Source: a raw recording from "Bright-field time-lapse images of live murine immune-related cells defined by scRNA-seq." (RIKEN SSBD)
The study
The depositors filmed single live mouse cells without labels, then isolated each with an automated cell picker and profiled it by single-cell RNA sequencing, which gave its type. One set covers three cell lines (T cell, leukemia, hematopoietic progenitor); the other covers primary blood CD4+ T, CD8+ T and B cells.

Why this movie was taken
It is one of many single-cell recordings pairing bright-field appearance with a sequencing-defined type. This cell was assigned to the hematopoietic progenitor line; the three lines were apparently imaged as a mixture (inferred from the file name). Nikon Ti2-E, 20x objective, one focal plane, greyscale; brightness is optical contrast and depends on focus, not a reporter. 30 frames, 1 min apart, 0 to 29 min. The field is a 32 x 32 µm crop, enlarged 4x to 400 x 400 px (0.08 µm per pixel as shown), with one fixed contrast and no frames dropped or averaged. The crop appears to be re-centred on the cell in each frame (inferred), so travel cannot be read. No treatment, stimulus or control is recorded; medium, temperature and substrate are unknown.

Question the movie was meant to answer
None is stated for this cell; what do its outline, size and internal texture look like over 29 min, and do they change?

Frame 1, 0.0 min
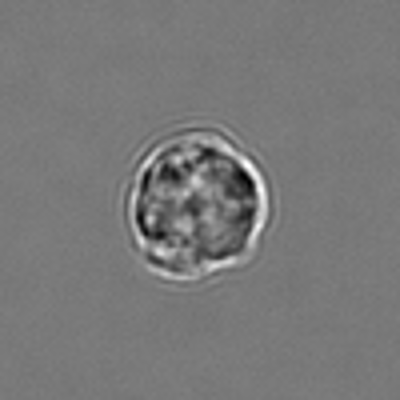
This is a single mouse hematopoietic progenitor-line cell, a blood precursor that lives suspended or loosely attached. Such cells typically have a large nucleus within a thin rim of cytoplasm packed with ribosomes, mitochondria and vesicles. An actomyosin cortex under the membrane holds the cell round against its internal pressure; where the cortex weakens, detaches or polymerizes new actin, the surface can bulge, fold or protrude within a minute or so. With no stimulus recorded, the movie follows this resting behaviour: whether the cell keeps its shape, size and internal organisation over 29 min before being picked for sequencing.

At the start the cell is intact and nearly round, about 11 by 12 µm, with a continuous edge and no long protrusion or trailing uropod, so it is not visibly polarized for migration. Its surface is not perfectly smooth: shallow bulges and a slight indentation on the lower flank suggest uneven cortical tension or low membrane ruffles. The interior is coarsely mottled, probably organelles and vesicles overlying the nucleus, with a smoother patch in one half that may be nuclear. Without a label, and in one focal plane, the nuclear boundary cannot be assigned. Nothing suggests division, or the shrinkage and blebbing of apoptosis.

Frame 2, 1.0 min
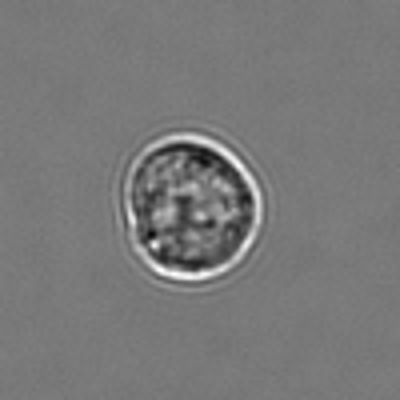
The progenitor rounds up within a minute: the bulges and the indentation on its lower flank are gone, leaving a smooth, slightly egg-shaped outline with only a small kink on one side. Overall size stays near 11 by 12 µm, so the cell changed its surface shape without obvious swelling or shrinkage. Probably the actomyosin cortex re-tensioned under the folds and pulled them flat, while low ruffles were taken back in as their actin disassembled. In lymphocytes, smaller actin-supported relief, the microvilli, can be resorbed within seconds (PMC7516127), so a minute is ample time. The cell could also have rolled, moving the folds out of profile, or shifted through focus, which would sharpen the rim.

The interior mottling has also rearranged, and a compact refractile body, perhaps a vesicle or granule, now shows near the kinked edge. A change this broad fits rolling or refocusing at least as well as organelle transport. The smoother patch is no longer distinct, which weakens its reading as nucleus.

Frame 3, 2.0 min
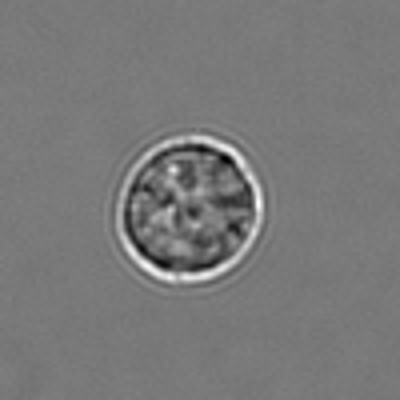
The progenitor is now almost circular, about 11.6 by 11.8 µm: the kink has smoothed out, and the narrower axis has widened by a little under 1 µm. An evenly tensioned actomyosin cortex would pull a pressurized cell toward this shape. An egg-shaped cell turned partly end-on would look the same, so the slightly larger profile is not evidence of swelling. A shallow flattening on the upper flank shows that the surface is still not perfectly uniform.

The interior supports turning more than local remodelling. The refractile body beside the former kink is gone from there, and a similar one lies about 6 µm away near the opposite end. Motor-driven transport could cover that distance in a minute, but the whole mottled pattern has changed too, which probably means that the cell rolled and carried its contents round. At one frame per minute the two bodies cannot be matched, and a focus shift could also contribute.

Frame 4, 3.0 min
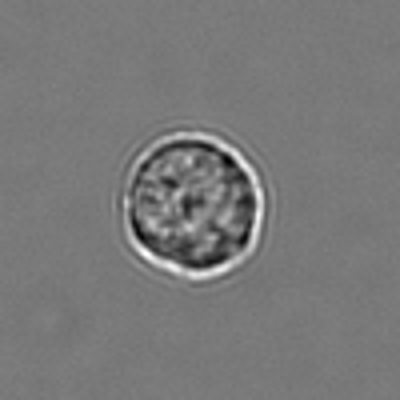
The progenitor's surface becomes slightly uneven again, so the near-circular shape at 2 min was transient. The outline is now faintly angular, with a shallow dent on the lower flank and straighter stretches between blunt corners. The cell measures about 11.2 by 11.9 µm, a half-micron narrowing on one axis that is too small to show volume loss. Small local differences in cortical tension or membrane-cortex attachment, as myosin and actin turn over, would probably produce such relief. No bleb or lamellipodium forms.

Large-scale rolling looks less likely over this minute than over the last one: the upper-flank flattening stays in place with the same dense patch beneath it, and a dense spot remains near the centre. The finer mottling still changes, and the refractile body fades, with only a weaker spot about 1.5 µm away. Organelle jostling, a slight tilt or a focus shift could each explain this, so its movement cannot be traced.

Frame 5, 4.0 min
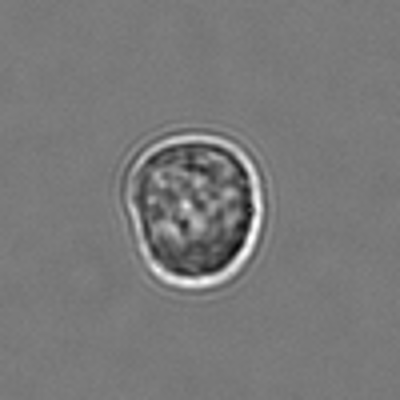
The progenitor lengthens slightly into a lopsided egg, about 12.3 by 10.7 µm, with a broad half and a narrower, tapered half. Its projected area barely changes, so this is a shape change rather than swelling. The taper starts abruptly at a shallow notch on one flank, and just above it the edge bulges as a low shoulder with a pale, organelle-poor margin. Cortex contracting at the notch or below it, with cytoplasm pushing into a softer patch beside it, would probably give this form. A membrane fold, or a ruffle seen slightly out of focus, is also possible. It is too shallow to call a bleb, and one frame cannot show that the cell is polarizing.

The earlier dent and flattened flank are smoothed out. The landmarks that argued against rolling at 3 min, including the dense central spot, can no longer be matched, so turning again becomes plausible. A bright body now near the centre cannot be linked to the earlier one.

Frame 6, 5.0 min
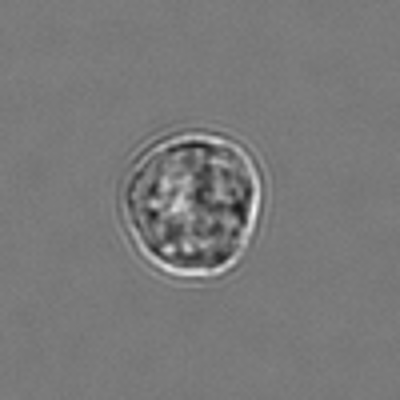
The progenitor takes back most of its lengthening within a minute, so the elongated egg at 4 min was a passing deformation and not the start of sustained polarization. Its long axis shortens from about 12.3 to 11.3 µm while its width stays near 10.8 µm. The notch and shoulder are gone, replaced by a blunt corner on that flank and a flatter stretch on the opposite lower flank. Cortical tension has probably evened out around the notch while shifting elsewhere, though turning of a lopsided cell would also shorten its profile. The smaller projected area is not good evidence of volume loss, because the thinner, fainter rim suggests a focus change.

Two compact refractile bodies, perhaps vesicles or lipid droplets, now lie about 1.7 µm apart near the narrower end, where none stood out before. With the whole mottling rearranged, they more probably came into view through tilt or refocusing than formed there. No bleb or protrusion appears.

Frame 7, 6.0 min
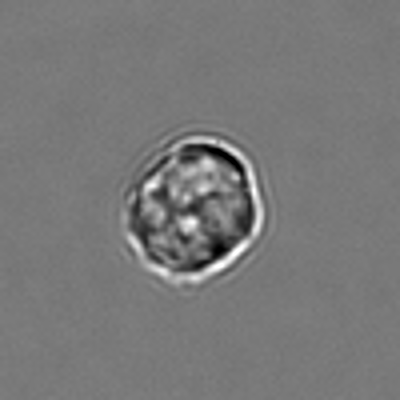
The progenitor's surface becomes more uneven again, going from a smooth, rounded outline to an angular one with straighter flanks meeting at blunt corners. It still measures about 11 by 11.6 µm, so it is changing its surface without clear swelling or shrinkage. Along one upper flank the edge is now doubled: a thin outer contour lies somewhat under 1 µm outside a brighter inner line, with little granular material between them. This could be a low ruffle or fold seen edge-on, or membrane lifted off the cortex as a very shallow bleb. Overlapping edges of a tilted cell would look similar, so detachment is not shown. Farther along that side the rim weakens, probably because the surface curves out of focus.

The paired refractile bodies are no longer recognizable, and a single bright body now lies near the centre. The coarser mottling and deeper dark crescent under the opposite upper edge suggest tilt or refocusing, so organelle movement cannot be traced.

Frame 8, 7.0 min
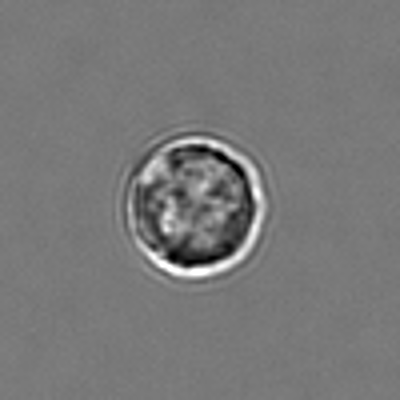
The progenitor rounds up again, losing its blunt corners and straight flanks within a minute to become nearly circular, about 10.9 by 11.2 µm. This is the second clear return from an angular to a round outline, after 2 min, which fits a cortex whose local tension differences keep arising and evenly relaxing. A shallow dent remains on one upper flank, with a slight bulge below it. The profile is a little smaller, but refocusing or rolling could account for that without volume loss.

On the opposite upper flank, the separated double edge has closed into a pale, organelle-poor patch touching the rim. A retracting ruffle or a shallow bleb regaining its cortex could do this, but a faint second contour now runs under the adjacent flank, so a fold turned to a new angle is equally possible.

The central refractile body is gone, and an elongated one lies about 1.7 µm away; with the mottling rearranged, they cannot be matched.

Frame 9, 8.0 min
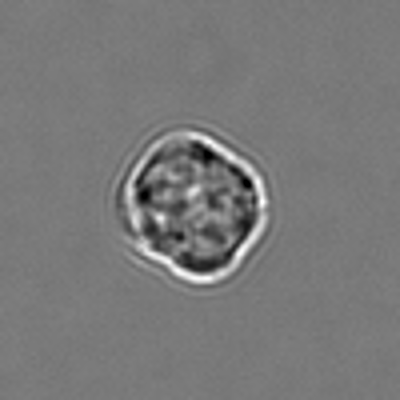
The progenitor's surface buckles out of round again, this time more strongly. Within a minute the near-circle becomes a blunt polygon of about 11.3 by 12.3 µm, with a clear concave notch on one lower flank beside a rounded lobe. The upper flank that carried a shallow dent is now a long straight stretch. Probably the cortex is contracting at the notch and along the flat flanks, while internal pressure pushes cytoplasm out between them. The lobe has a continuous rim and dense contents, so it does not look like a clear, freshly detached bleb.

Turning a smooth, nearly circular cell would not by itself produce a concave notch unless one was hidden on another face, so real surface deformation is more likely. The interior cannot settle the point: its mottling is no more alike between these two minutes than between widely separated ones, so no landmark shows that the cell stayed still, and some rolling or refocusing remains possible. The pale patch and inner second contour on the opposite side are gone, consistent with a short-lived fold. The slightly larger profile does not establish swelling.

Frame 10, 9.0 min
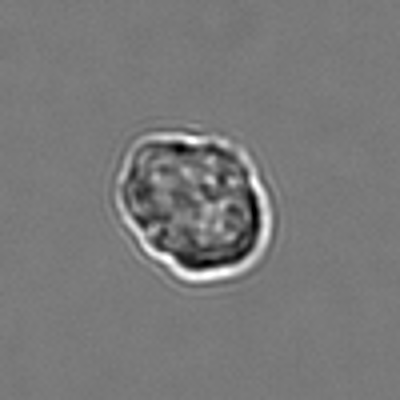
The progenitor deforms further instead of rounding up. It lengthens along a diagonal to about 13.3 µm, stays near 10.6 µm across, and pushes out a broad lobe where a lower flank was straight at 8 min. The notch on the other lower flank persists in nearly the same place, the first clear indentation to outlast a minute. New shallow dents appear on the upper flank, near the lobe's upper shoulder and on the opposite side. Probably cortical contraction is holding the notch and starting at the new dents, while pressure moves cytoplasm into the softer side.

The lobe has a thick rim and a dark crescent beneath it, with a thin inner contour about 1 µm inside the edge. This could be an organelle-poor margin where membrane or new actin has advanced, but a steeper, defocused edge would look similar, so a bleb is not shown.

A bright body near the persistent notch may be the same one, shifted about 1 µm, whereas the central streak is lost. Some tilt therefore remains likely, and neither polarization nor swelling is established.

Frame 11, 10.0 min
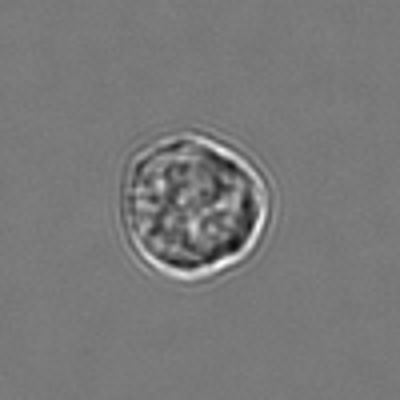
The progenitor pulls its lobe back within a minute and returns to a compact, bluntly angular outline of about 11.4 by 11.8 µm. The lengthening of 8 to 9 min was therefore a larger version of the earlier passing deformations, not the start of lasting polarization. The persistent notch is gone, and its flank is now smoothly convex. Probably the contracted cortex there relaxed as tension rose over the lobe, driving cytoplasm back. Relaxation is incomplete: a shallow dent now marks the lower flank where the lobe had bulged, and the opposite upper flank is nearly straight.

At the blunt corner between them, the edge splits briefly around a small pale, organelle-poor wedge, possibly a low ruffle or fold. The rim is thinner all round and almost lost along one side, so focus or tilt has also changed; the smaller profile does not show volume loss. The mottling is rearranged and no internal body can be matched, so rolling could have contributed to the rounding and moved the notch out of profile.

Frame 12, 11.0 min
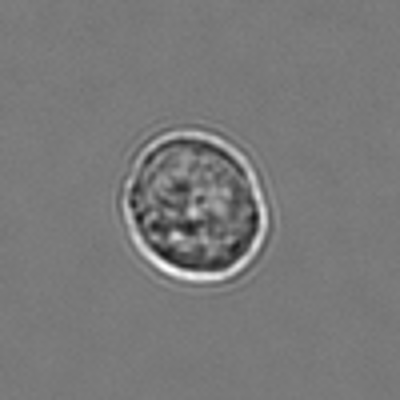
The progenitor completes the relaxation left unfinished at 10 min: its corners, straight upper flank and lower-flank dent give way to a smooth, slightly egg-shaped outline of about 11.5 by 12.1 µm. This is another return to a rounded form after the strong buckling of 8 to 9 min, so the cortex can still recover its shape. Tension has probably evened out as contracted patches relaxed and small folds were drawn flat, including the one at the pale wedge, which is gone. A small step in one side flank and a gentle flattening opposite it show that the surface is not fully uniform.

Coarse granules now lie mostly in the lower half, while the upper half looks finer and more even, possibly where the nucleus lies, with organelles gathered beside it. The rim is also thicker and continuous all round, so refocusing or rolling could have exposed this arrangement and smoothed the profile. Neither organelle clustering nor swelling is established.

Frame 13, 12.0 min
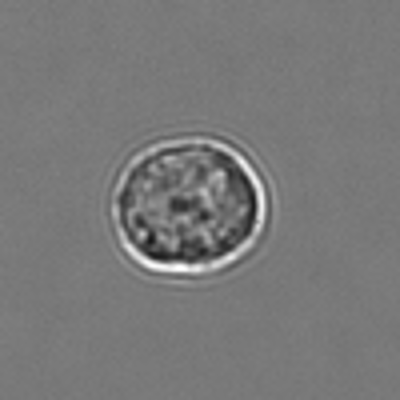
The progenitor does not hold its smooth egg shape: within a minute it flattens along one axis and widens along the other, becoming a low oval of about 12.2 by 10.9 µm whose long axis now lies across the previous one. Probably the cortex tightened over the lower flank, now nearly straight with a very shallow dent, and pressure pushed the sides outward. The deformation is gentler than the buckling at 8 to 9 min, with no lobe, bleb or protrusion, and the step in the side flank has smoothed out.

A simple turn of the egg in the image plane would also swing its axis, but it should carry the coarse granules with it, and the coarsest texture still lies toward the lower edge. Tilting out of plane remains possible: the dense band and bright body there have broken up or left focus, and the dark patch near the centre is only a possible match. The slightly smaller profile does not show volume loss.

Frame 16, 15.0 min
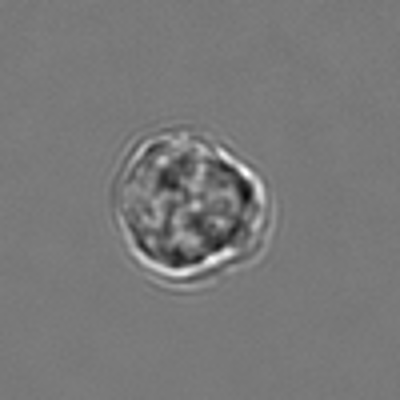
The progenitor makes its surface strongly uneven again, and this time the change builds over several minutes into a protrusion. The oval shortens to a rounder form by 13 min, with a straight, slightly dented lower flank ending in a finely textured shoulder. By 14 min the upper flank above that shoulder has flattened too, and a faint, pale contour spans the shoulder about 2 µm outside the rim and runs along the lower flank, so a thin sheet is already present. At 15 min an organelle-poor lobe, 1.5 to 2 µm deep, fills the corner between the two flanks more sharply, with a bright line separating it from the granular cell body.

Branched actin assembly probably pushes a thin ruffle out at this corner while cortex contracts along the flanks on either side. Pressure could instead squeeze cytosol into a weak patch as a bleb, but the faint, broad margin at 14 min looks thin rather than inflated, and a bleb cycle elsewhere typically takes about a minute (PMC4632591). A tilted fold could look alike, and bright-field cannot show whether actin lies beneath the membrane.

The upper edge also breaks into small bumps, perhaps low ruffles, though the fading rim suggests some refocusing. The cell body remains about 11 to 12 µm across, without clear swelling or shrinkage, and its mottling cannot be tracked.

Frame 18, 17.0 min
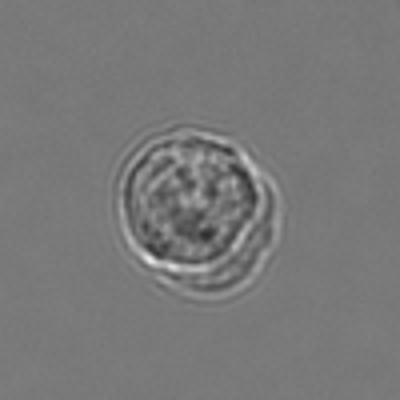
The progenitor keeps its organelle-poor margin and widens it along the cell edge, the first protrusion to persist over several minutes. At 16 min the body indents beside the corner and the outer contour runs along both adjoining flanks. By 17 min it forms a continuous crescent, up to about 2.5 µm deep, wrapping roughly a third of the cell. The outer edge reaches little farther than the faint sheet of 14 min, so the sheet has mainly spread sideways and become better defined. The granular body behind it stays near 11.3 µm across, so the sheet adds to the body rather than elongating it.

Its breadth, internal wavy lines, nicked outer edge and lifetime of at least three minutes favour a lamellipodium or folded ruffle over a bleb, since blebs are typically rounded, pressure-inflated bulges (PMC3989058). Branched actin polymerization probably drives it, using membrane from surface folds, with organelles largely excluded by the actin mesh. Part of its clarity may come from refocusing or flattening of the cell, because the body's rim has lost about a third of its contrast. The cell is now clearly asymmetric, but attachment and migration cannot be judged.

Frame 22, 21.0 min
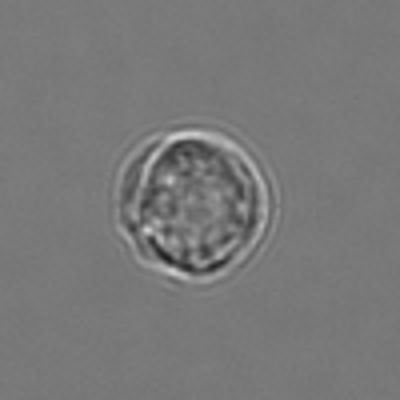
The progenitor comes to have organelle-poor margins on both sides of its granular body, and the balance then shifts from the first side to the opposite one. Already at 18 min the original sheet is down to about 1.5 µm, while a pale margin about 2 µm deep, bounded inside by a bright arc, has appeared opposite. By 19 min both are about 3 µm deep, leaving a granular core of only about 8 µm between them and stretching the cell to about 14 to 15 µm. At 20 min a ragged bump forms on the newer margin. By 21 min the original sheet is a rim of about 1 µm, and a crescent nearly 2 µm deep lies on the opposite flank.

Because both margins coexist from 18 to 20 min, rolling one sheet around the cell is not enough. Actin assembly probably shifted between competing sites while the older sheet retracted, so polarity is unstable; in other cells lamellipodia also appear transiently and travel around the edge without a changing external signal (PMC3914813). Alternatively, the cell spread as one broad skirt and its granular body slid across it, narrowing the margin ahead and exposing one behind. With the crop re-centred, these cannot be separated. The sheet's smoother, domed edge at 19 to 20 min weakens my case against pressure-driven blebbing.

Granules now ring a finer-textured centre, possibly the nucleus, though focus has changed. The compact outline, about 12.3 µm, shows recovery, not established volume loss.

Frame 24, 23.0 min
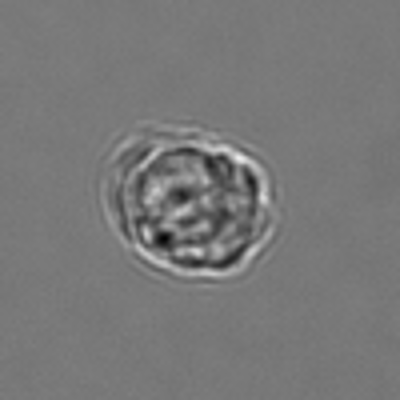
The progenitor enlarges its new organelle-poor margin, then spreads it around the body, so the side switch at 21 min has held for at least two more minutes. By 22 min the crescent has deepened from about 2 to 3 µm, with faint inner lines and a small granule or fold within it, while the granular body narrows to about 10 by 13 µm. By 23 min the margin is shallower, mostly 1 to 2 µm, but reaches along the adjoining upper flank in several stacked contours. The body has shortened into a rounder form, and a small pale wedge appears on the opposite flank.

These layered lines favour an actin-driven ruffle folding back and spreading sideways over a smooth bleb, probably as assembly moves along the edge while cortex tightens the body. Some rolling could also redistribute the sheet.

The granule ring is lost and coarse, dense spots now cross the centre, so the nuclear reading at 21 min is not supported; tilt or refocusing may explain this.

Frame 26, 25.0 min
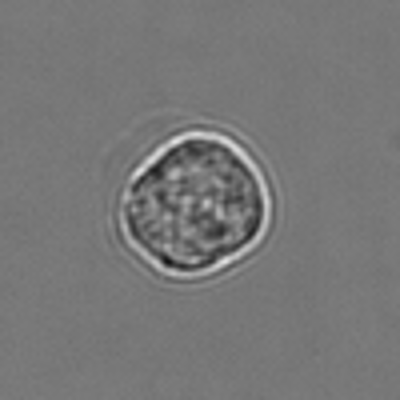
The progenitor gathers its spread-out margin into one broad sheet, which then nearly fades from view. By 24 min the stacked contours are replaced by a single organelle-poor lobe about 3 µm deep, centred where the side and upper flanks meet, while the granular body rounds to just under 12 µm and the small opposite wedge disappears. Actin assembly probably concentrated at that site as cortical tension smoothed the rest of the surface. The lobe's blunt corners and straight edges favour a thin lamellipodium or ruffle over a domed bleb.

At 25 min only a faint arc remains, still about 3 µm from the body, so the sheet has not simply been pulled back. The body's rim is as bright and as wide as a minute earlier, which gives no support for a general change of focus; more probably the sheet itself thinned, or lifted away from the focal plane. Earlier compact outlines may therefore also have carried sheets too thin to see. The body is blunt-cornered again, about 12 µm across, with a straight flank beneath the arc, possibly from local cortical tension.

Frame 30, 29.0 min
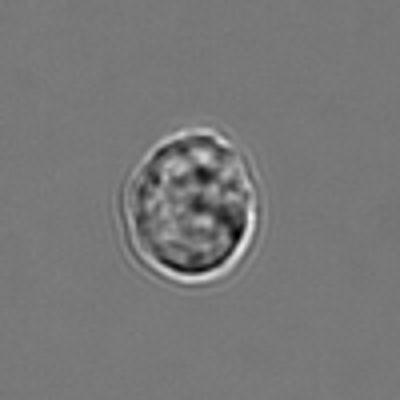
The progenitor ends the movie without its protrusion, back to a compact body with small, short-lived surface dents. The faint arc of 25 min is gone at 26 min and no sheet returns through 29 min, although rim thickness and texture vary. The sheet therefore probably did retract, as its actin disassembled and membrane returned to surface folds, though one lying out of focus cannot be excluded.

The cortex keeps reshaping the body. A shallow dent on an upper flank at 26 min gives way to a notch on one side at 27 min, then a sharp step on the opposite upper flank at 28 min. By 29 min the cell is an oval of about 10.4 by 12.3 µm, with a smooth lower end and a nicked, thin-rimmed upper flank. Shifting cortical contraction probably drives this, with some rolling, since the mottling cannot be matched between minutes.

Its size remains close to that at the start, without division or apoptotic blebbing: the cell changed shape repeatedly, but neither lasting polarity nor volume change is established.

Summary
This hematopoietic progenitor-line cell balances internal pressure against a thin actomyosin cortex, so local changes in contraction or actin assembly probably reshape its surface within a minute. From 0 to 7 min it alternates between dented or angular and nearly round outlines, rounding at 1 to 2 and 7 min. At 8 to 9 min it buckles strongly, holding one notch for two frames and lengthening to about 13.3 µm, then recovers by 11 min. A faint organelle-poor margin about 2 µm deep is present at one corner by 14 min, sharpens at 15 min and by 17 min wraps about a third of the body, probably as an actin-driven lamellipodium or ruffle. Margins lie on opposite sides of the body at 18 to 20 min, each about 3 µm deep at 19 min; the newer one dominates from 21 min and is about 3 µm deep at 22 and 24 min. It fades at 25 min, although the body's rim stays equally sharp, and is gone from view at 26 min. The cell ends compact, about 10.4 by 12.3 µm, without dividing or showing apoptotic blebbing.

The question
The movie answers the question partly. The outline clearly changes: it is nearly round with shallow dents at 0 min, rounded at 5 min, buckled at 9 min, flanked by a broad sheet at 17 min and compact again at 29 min. Body size shows no sustained trend, staying mostly near 11 to 12 µm across, with an area inside the bright rim of about 90 to 98 µm² in most frames; the margins temporarily stretch the whole profile to about 14 to 15 µm at 19 min. One focal plane cannot give volume. The interior stays coarsely mottled, but neighbouring minutes are, with few exceptions, no more alike than distant ones; rolling, refocusing and organelle movement cannot be separated, and no nucleus can be assigned. Re-centring hides any travel.

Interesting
1. The progenitor makes deep, lasting organelle-poor margins only from about 14 to 25 min, with no recorded stimulus; earlier ones are shallow and brief. This could be a spontaneous burst of actin assembly, perhaps while touching the substrate. Another cell of this line also shows a pale sheet fading to a faint arc and later makes dark, rounded, bleb-like bulges, so the line may make both kinds of protrusion. I am fairly confident of the protrusion, less of its mechanism or timing, since sheets can be too thin or too far from focus to see. F-actin and membrane reporters in z-stacks every few seconds, with Arp2/3 or myosin inhibition, would separate ruffles from blebs.

2. The dominant margin shifts to the opposite flank between 18 and 21 min, which could reflect competing polarity sites, or the granular body sliding across one broad skirt. My confidence is moderate to low, because rolling may contribute. A Rac activity sensor with 3D imaging on a defined adhesive surface, without re-centring, could test it.

3. The cell repeatedly recovers a rounded outline, even after the 8 to 9 min buckling, suggesting cortical tension that relaxes within minutes. I am moderately confident of the recovery and unsure of the cause. Imaging labelled myosin II with and without blebbistatin, on cells held against rolling, would test it.

